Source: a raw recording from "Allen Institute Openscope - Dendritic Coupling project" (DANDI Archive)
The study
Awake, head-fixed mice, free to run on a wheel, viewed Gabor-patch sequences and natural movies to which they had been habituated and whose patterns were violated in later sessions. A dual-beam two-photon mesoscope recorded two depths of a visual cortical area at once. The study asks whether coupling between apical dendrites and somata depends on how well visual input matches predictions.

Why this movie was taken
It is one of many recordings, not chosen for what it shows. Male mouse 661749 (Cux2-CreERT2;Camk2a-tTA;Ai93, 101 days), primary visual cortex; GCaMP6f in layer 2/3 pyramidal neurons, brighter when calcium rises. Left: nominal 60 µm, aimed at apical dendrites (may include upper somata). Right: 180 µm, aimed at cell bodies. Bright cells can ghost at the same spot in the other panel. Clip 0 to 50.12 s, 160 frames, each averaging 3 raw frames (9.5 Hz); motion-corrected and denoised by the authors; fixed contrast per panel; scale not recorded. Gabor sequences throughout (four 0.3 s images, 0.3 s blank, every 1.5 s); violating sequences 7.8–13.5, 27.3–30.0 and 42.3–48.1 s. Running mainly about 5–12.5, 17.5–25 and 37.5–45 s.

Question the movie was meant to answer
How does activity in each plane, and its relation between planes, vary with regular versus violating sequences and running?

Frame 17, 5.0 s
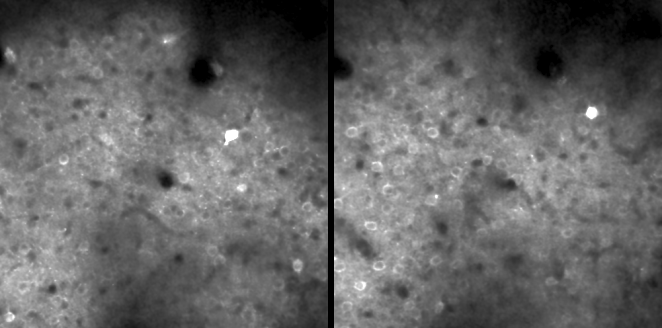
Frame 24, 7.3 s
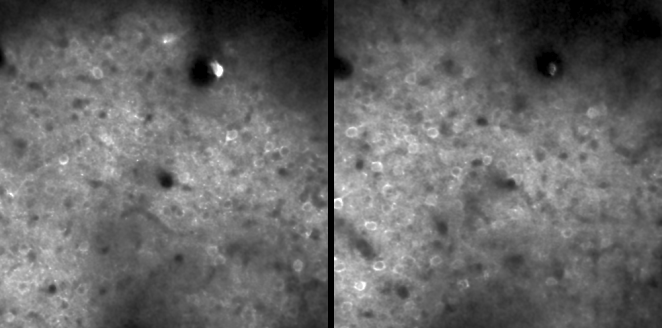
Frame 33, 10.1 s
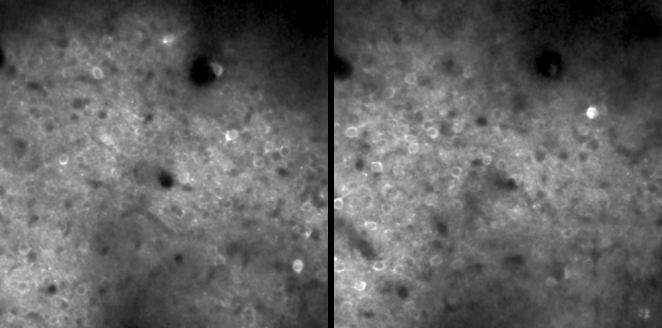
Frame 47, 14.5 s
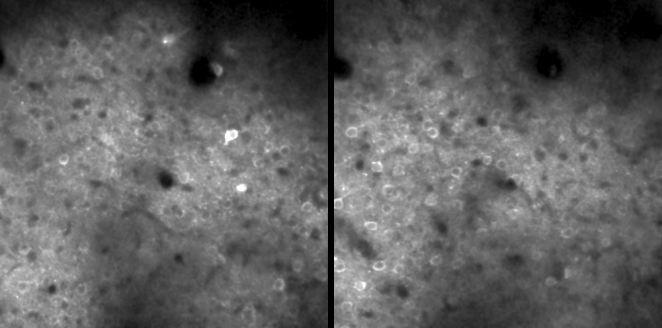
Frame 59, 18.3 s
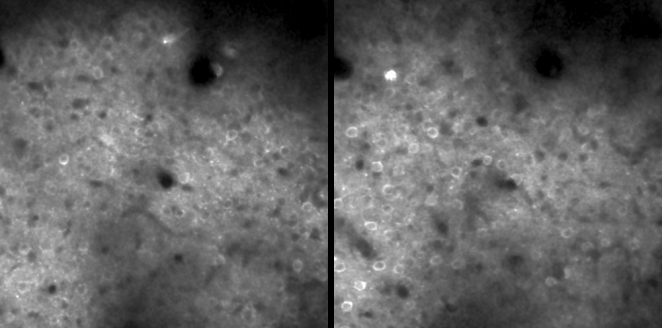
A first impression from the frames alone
Neighbouring shallow neurons with opposite running association. In the frames one of the pair is bright at 5.0-5.7, 8.5-9.8, 21.4-22.7 and 40.0-41.3 s, all in or at the start of running bouts, with only modest rises at rest (28.1-28.4, 48.5 s). Its neighbour is bright at 14.2, 27.7, 32.2, 33.7 and 36.9 s, all at rest, with a weak rise at 45.7 s just after running. The flat shallow onset rate with running in the summary may therefore hide running-preferring and rest-preferring cells that cancel. Cell-specific running modulation is known in visual cortex; such a clean split between close neighbours is worth testing. The 10.7 s flash of an unspecified member of the 14.2 s group, during running, could be an exception.

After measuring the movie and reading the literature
One runner, one picture-responder, sitting side by side
Two neighbouring brain cells in a mouse's visual cortex light up at different times, one mostly while the mouse runs and one only while it rests, but the "resting" cell fires in step with the flashed pictures together with several other cells, so 50 seconds cannot show whether it prefers rest or just a picture that happened to appear then.

First, what could not be tested: the orientation of each sequence, pupil, gaze, axial position and the rest of the session are not available here. Cause therefore stays open, and by running epoch the split is not significant for either cell (A p = 0.43, B p = 0.14).

The two cells and their timing are real. Two ring-shaped bodies lie about 26 pixels apart in the shallow plane. A is active in 3 of 3 running bouts but also in 2 of 4 rests; its 27.9 s event at rest (1.33 dF/F) exceeds the second bout. B is active in 0 of 3 bouts and 3 of 4 rests. By sequence B responds in 0 of 15 running and 6 of 18 resting ones (p = 0.017), or 8 of 18 counting small responses (p = 0.003), before allowing for picking this pair among 47 cells; four of its six main events come from one rest. The 10.8 s running flash is another cell. Drift, ghosting and repeated frames do not explain this; texture does shift slightly with running and covaries with A (r = -0.60), so a small focus contribution is not excluded.

B is not simply active at rest. Its six main rises fall early in the Gabor sequence (p = 0.005), better than at 99% of other trial periods, and 5 of 46 other shallow cells rise with it, against a null mean of 0.02; four of these are beyond 60 pixels. This looks like a shared visual preference. In a sister dataset each sequence takes one of four orientations at random; B's 6 of 33 fits such tuning if the same holds here. Against chance sampling alone, one partner answered two running sequences when B did not. Sampling and running suppression are about equally likely.

The wider ideas fare poorly. The shallow plane has nine cells positively related to running (shift maximum 5) and two negatively (shift mean 3.0), so rest cells do not visibly cancel running cells. Near pairs are no more different than shuffled ones (p = 0.19), though one strict opposite pair out of 19 arises in only 2.9% of time shifts. The pair could not be retested, as the previous day's shallow plane differs.

Cells of both running signs are already reported in V1 layer 2/3 of Allen mice (PMC8967903). No paper on this dandiset was found. What remains is one anecdotal pair and a warning: in a 50 s excerpt, a sparse picture-locked cell can pass for a rest-preferring one.

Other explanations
1. B genuinely rest-preferring. For: 0 of 15 against 6 of 18 sequences (p = 0.017), 0 of 15 against 8 of 18 (p = 0.003), lower baseline running (-0.018 against 0.063), slow elevation through 27-37 s, small extra bumps at rest. Against: p = 0.14 by epoch (0 of 3 against 3 of 4), 12 of 18 rest sequences without a main response, phase locking. Purely state-driven without a stimulus about 9%; as a contributor with tuning about 43%.
2. Axial motion/focus. For: texture falls with running and covaries with A (-0.60). Against: 2-3.5 dF/F transients, unchanged outlines, gain unchanged, A fires at rest. True axial motion was not measurable. About 3%.
3. Crosstalk or neuropil. Against: shallow 11-15 times the deep same-spot signal; partners survive removing the plane median. About 1%.
4. Violation response: 2 of B's 6 main events in violating blocks (27.6, 45.4 s), 4 in regular ones; rises precede the fourth image. About 1%.
5. Mixed or unresolved, such as pupil or gaze changes tied to running: no eye data here. About 3%.
Wider ideas, scored separately: cancellation of running and rest cells in the shallow plane, about 3% (9 positive against null max 5; 2 negative against null mean 3.0). Neighbour antagonism not supported (48 near pairs, p = 0.19; largest difference p = 0.61); but exactly 1 of 19 stricter near pairs is opposite, seen in only 2.9% of time shifts.

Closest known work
Nearest: PMC8967903 (opened passages). Allen two-photon data including layer 2/3 Cux2; all areas including V1 have many cells tuned positively and negatively to running, with VISp layer 2/3 examples of both. Same: opposite signs in one V1 layer 2/3 population. Differs: large sample, not close pairs or very shallow somata in the passages read. Left as new here: only one anecdotal close pair.
PMC11888233 (opened passages, a check, preprint): layer 2/3 locomotion modulation differs under M2+ and M2- modules; 528 of 591 locomotion-tuned cells positive. Differs: gain difference, no M2 map here.
PMC5030095 (opened passages): excitatory cells diverse across darkness and visual stimulation.
PMC5289925 (abstract only): stable, distinct degrees of locomotion modulation per neuron.
PMC7092962 (abstract only): responsiveness varies with depth; not running.
PMC10192216 (opened): similar stimulus, random mean orientation per sequence, the key confound; different dataset.

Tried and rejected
Deep-plane crosstalk, in-plane drift, repeated frames, surprise response, shared plane brightness (5 of 5 partners survive), cancellation by an excess of rest cells, and neighbour antagonism. Defocus judged unlikely rather than excluded.
Processing of the raw data: each frame averages 3 raw frames (0.31 s), so phases carry about 0.16 s uncertainty, but averaging cannot create B's alternation with A or 1.5 s locking (jitter R 0.67-0.93). Clipping only trims peaks. The authors' denoising could smooth time courses or share signal between pixels; raw frames were not available to check. The 50 s excerpt (480 of 37,454 raw frames, 3 bouts) could well have produced the clean split by chance. Speed is known only in 2.5 s bins, so run edges are uncertain.

